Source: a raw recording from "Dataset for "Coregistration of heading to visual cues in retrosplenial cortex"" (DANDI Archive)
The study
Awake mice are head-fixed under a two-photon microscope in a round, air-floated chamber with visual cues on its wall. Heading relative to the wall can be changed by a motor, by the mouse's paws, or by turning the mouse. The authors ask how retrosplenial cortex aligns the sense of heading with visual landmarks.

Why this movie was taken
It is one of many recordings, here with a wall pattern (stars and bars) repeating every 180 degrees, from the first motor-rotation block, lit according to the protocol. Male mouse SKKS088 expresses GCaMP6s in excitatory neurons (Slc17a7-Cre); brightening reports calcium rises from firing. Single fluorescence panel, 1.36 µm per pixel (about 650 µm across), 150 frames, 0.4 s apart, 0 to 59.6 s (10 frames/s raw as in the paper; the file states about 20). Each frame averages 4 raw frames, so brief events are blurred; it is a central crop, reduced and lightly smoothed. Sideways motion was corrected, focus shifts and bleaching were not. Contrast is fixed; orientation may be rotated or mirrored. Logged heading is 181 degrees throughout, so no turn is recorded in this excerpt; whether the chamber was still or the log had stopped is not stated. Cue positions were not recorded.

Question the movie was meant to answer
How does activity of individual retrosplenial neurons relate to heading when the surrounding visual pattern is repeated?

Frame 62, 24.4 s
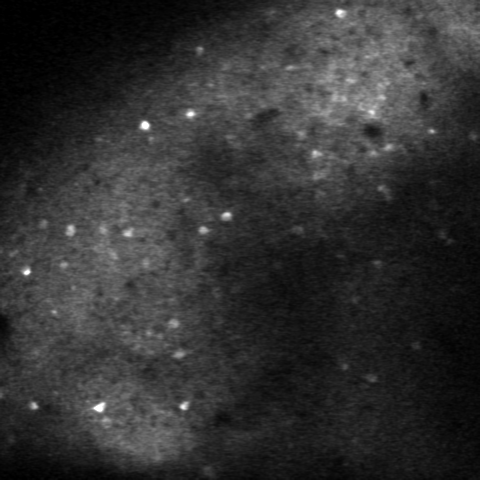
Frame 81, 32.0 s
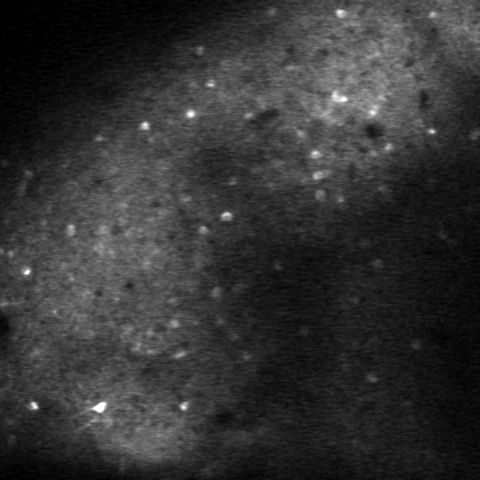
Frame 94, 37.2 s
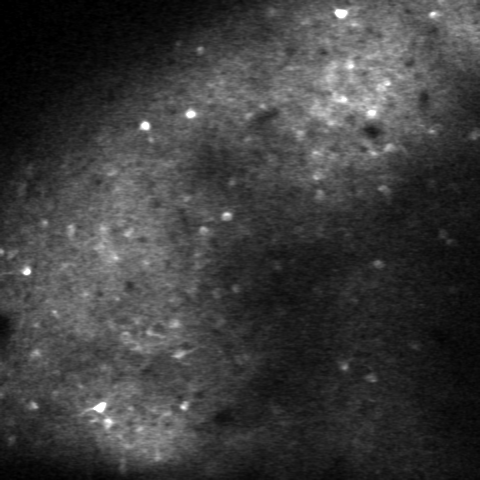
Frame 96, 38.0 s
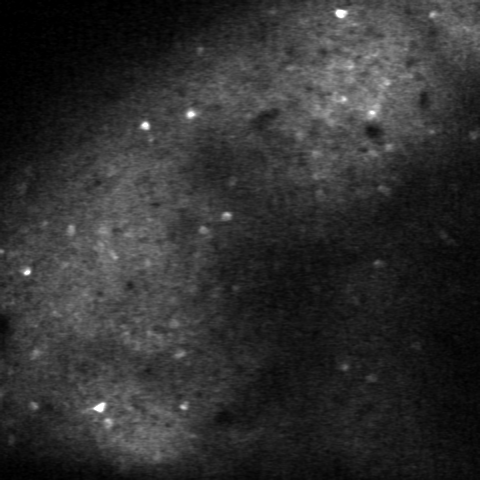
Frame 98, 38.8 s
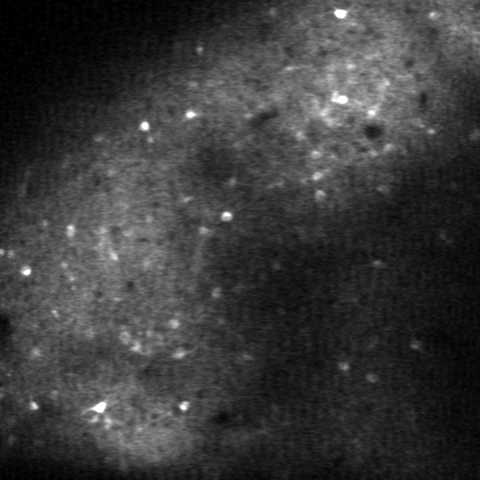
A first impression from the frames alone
Runs of brief field-wide bursts spaced 1.2 to 1.6 s apart at one logged heading. Seen: near 24.8, 26.4, 28.0, 29.6 and 31.2 s, and again near 42.0, 43.6, 44.8 and 46.0 s, neuropil and distant somata brighten together within a frame or two while gaps between cells hardly change. Established: GCaMP6s lags and smooths firing, so underlying events are probably shorter. Inference: the regular spacing resembles a slow population rhythm of quiet wakefulness or drowsiness, rhythmic paw movement on the floating chamber, or abnormal synchrony from indicator expression. It would also contaminate any tuning curve unless removed.

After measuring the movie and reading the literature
Irregular field-wide calcium flashes in retrosplenial cortex
In one mouse, while its logged heading was unchanging, the whole imaged patch of retrosplenial cortex brightened together 25 times in a minute; in 19 of the 25 flashes more individual cells joined in than in quiet moments, so they are not just a laser flicker, but they keep no steady beat and the film cannot show their cause.

The first reader saw the retrosplenial field brighten as a whole in short, evenly spaced bursts while logged heading stayed at 181 degrees. The bursts are there: 25 in the minute above 8%, median width 0.75 s, at the listed times and across the field together. They are not limited to the two runs.

The even spacing mostly fails. Gaps run from 1.2 to 6.4 s with a spread no narrower than random peaks with a dead time; the neat run at 24.8-31.2 s appears in 10-29% of shuffles, and the second run has no rhythm. A loose preference for 1.2-1.6 s remains.

What cannot be tested comes first: there is no field potential, paw, pupil, laser or focus record, so the cause is open. Several measurements lean towards an instrument effect. The mean rise is nearly proportional to brightness, neuropil falls to 20% within 0.8 s, one axis of shift correlates at -0.38, a fixed regional residual follows the bursts, and only 8 of 25 events stand out when cell changes of either sign are scored.

Even so, flicker alone does not explain them. With gain divided out, 7.2% of 105 cells rise in an event against 2.1% in shifted data, and 19 of 25 events exceed quiet frames; those cells outlast the neuropil flash in 20 of 22 events. Left and top right differ in 15 of 24 events against 0 of 24 in a synthetic gain movie, and the outline of dark holes is unchanged, which speaks against refocusing. Real activity takes part, then, but how much of the neuropil flash is neural is not proven.

Could the processing have made it? Averaging four raw frames blurs events and coarsens the gaps, so apparent evenness may partly come from sampling; cropping and fixed contrast cannot create field-wide changes. The excerpt is one minute.

The same class appears in the frozen-log part of 16005621, same mouse (9 events in 43 s; 6 of 12 pass the cell test), and as 1, 0, 0 and 1 in its rotating part and three rotating recordings, 4 weaker in 16005632. The clear form is 2 of 6 movies, one mouse.

PMC5604087 describes interictal-like events of similar rate, size and brevity in GCaMP6 transgenics. Related Slc17a7 lines rarely had them, and this mouse lacks them in another recording, so I favour quiet-state synchrony slightly. The source paper passages found do not mention them. It is a caution for this recording, a new case of a known kind.

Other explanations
1. Laser, detector or light-leak flicker. For: proportional rise, fast neuropil decay, weak either-sign score (8 of 25). Against as the whole cause: gain-free recruitment in 19 of 25 events, regional differences in 15 of 24 against 0 of 24 in synthetic gain, noise law against detector gain. A leak would add equally everywhere, which it does not. A flicker added to real activity is not excluded. About 8% as main cause.

2. Axial motion. For: dy r -0.38; a fixed regional residual follows the bursts, r -0.91; residual gradients could be tilt. Against: hole structure unchanged (peak lower in 10 of 24); recruited cells outlast the flash in 20 of 22. No z record. About 7%.

3. Epileptiform events of GCaMP transgenics. For: rate 0.42 Hz, >10% and brief, gaps >=1.2 s, neuropil weight, as in PMC5604087. Against: there, related Slc17a7-Cre lines had 1/5 and 0/7, and retrosplenial events were smaller or rarer; here 0 events of this class in the same mouse's 16005627 and 1 during rotation in 16005621. Needs LFP; not possible here. About 25%.

4. Paw movement or arousal. No data; untestable here. About 10%.

5. Wrong time base. Against: logged turns in 16005632 are about 6.6 rpm at 10 frames/s, inside the paper's 3-7 rpm.

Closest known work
PMC5604087 (opened, passages; nearest): brief, >10%, field-wide calcium events at 0.1-0.5 Hz with 0.5-1 s refractory period in GCaMP6 transgenics, detectable in two-photon whole-field means and possibly mainly in neuropil. Differs: mostly Emx1-Cre;Ai93, LFP-confirmed, largest antero-laterally. What is left as new here: a similar-looking train in retrosplenial cortex of one TITL-GCaMP6s x Slc17a7-Cre mouse, with no LFP; I saw no entry for that cross in the passages read.

PMC9950142 (opened, passages): neuropil follows up/down states at about 0.9 Hz. Differs: anaesthetised somatosensory cortex, GCaMP6f.

PMC5519560 (abstract only): coherent neuropil modulations in mouse V1. Differs: V1, no burst timing.

PMC12894671 (abstract only): 5 Hz bouts in visual and retrosplenial cortex, voltage imaging. Differs: about eight times faster.

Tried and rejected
Pure gain change: rejected. My first recruitment figure (5.5% vs 0.4%) did not remove gain scaling, so it is replaced by a check. Either-sign change per event: weak, 8 of 25, reported as against. The brightest cells seemed static but many are clipped; only unsaturated cells are used. Clock-like rhythm: rejected. A null from the mean event shape was dropped because its kernel includes the next event; a first stripe measure was replaced. No travelling wave seen at this frame rate. In 16005632 only 4 cells passed the precision cut, so its weaker events are untested.

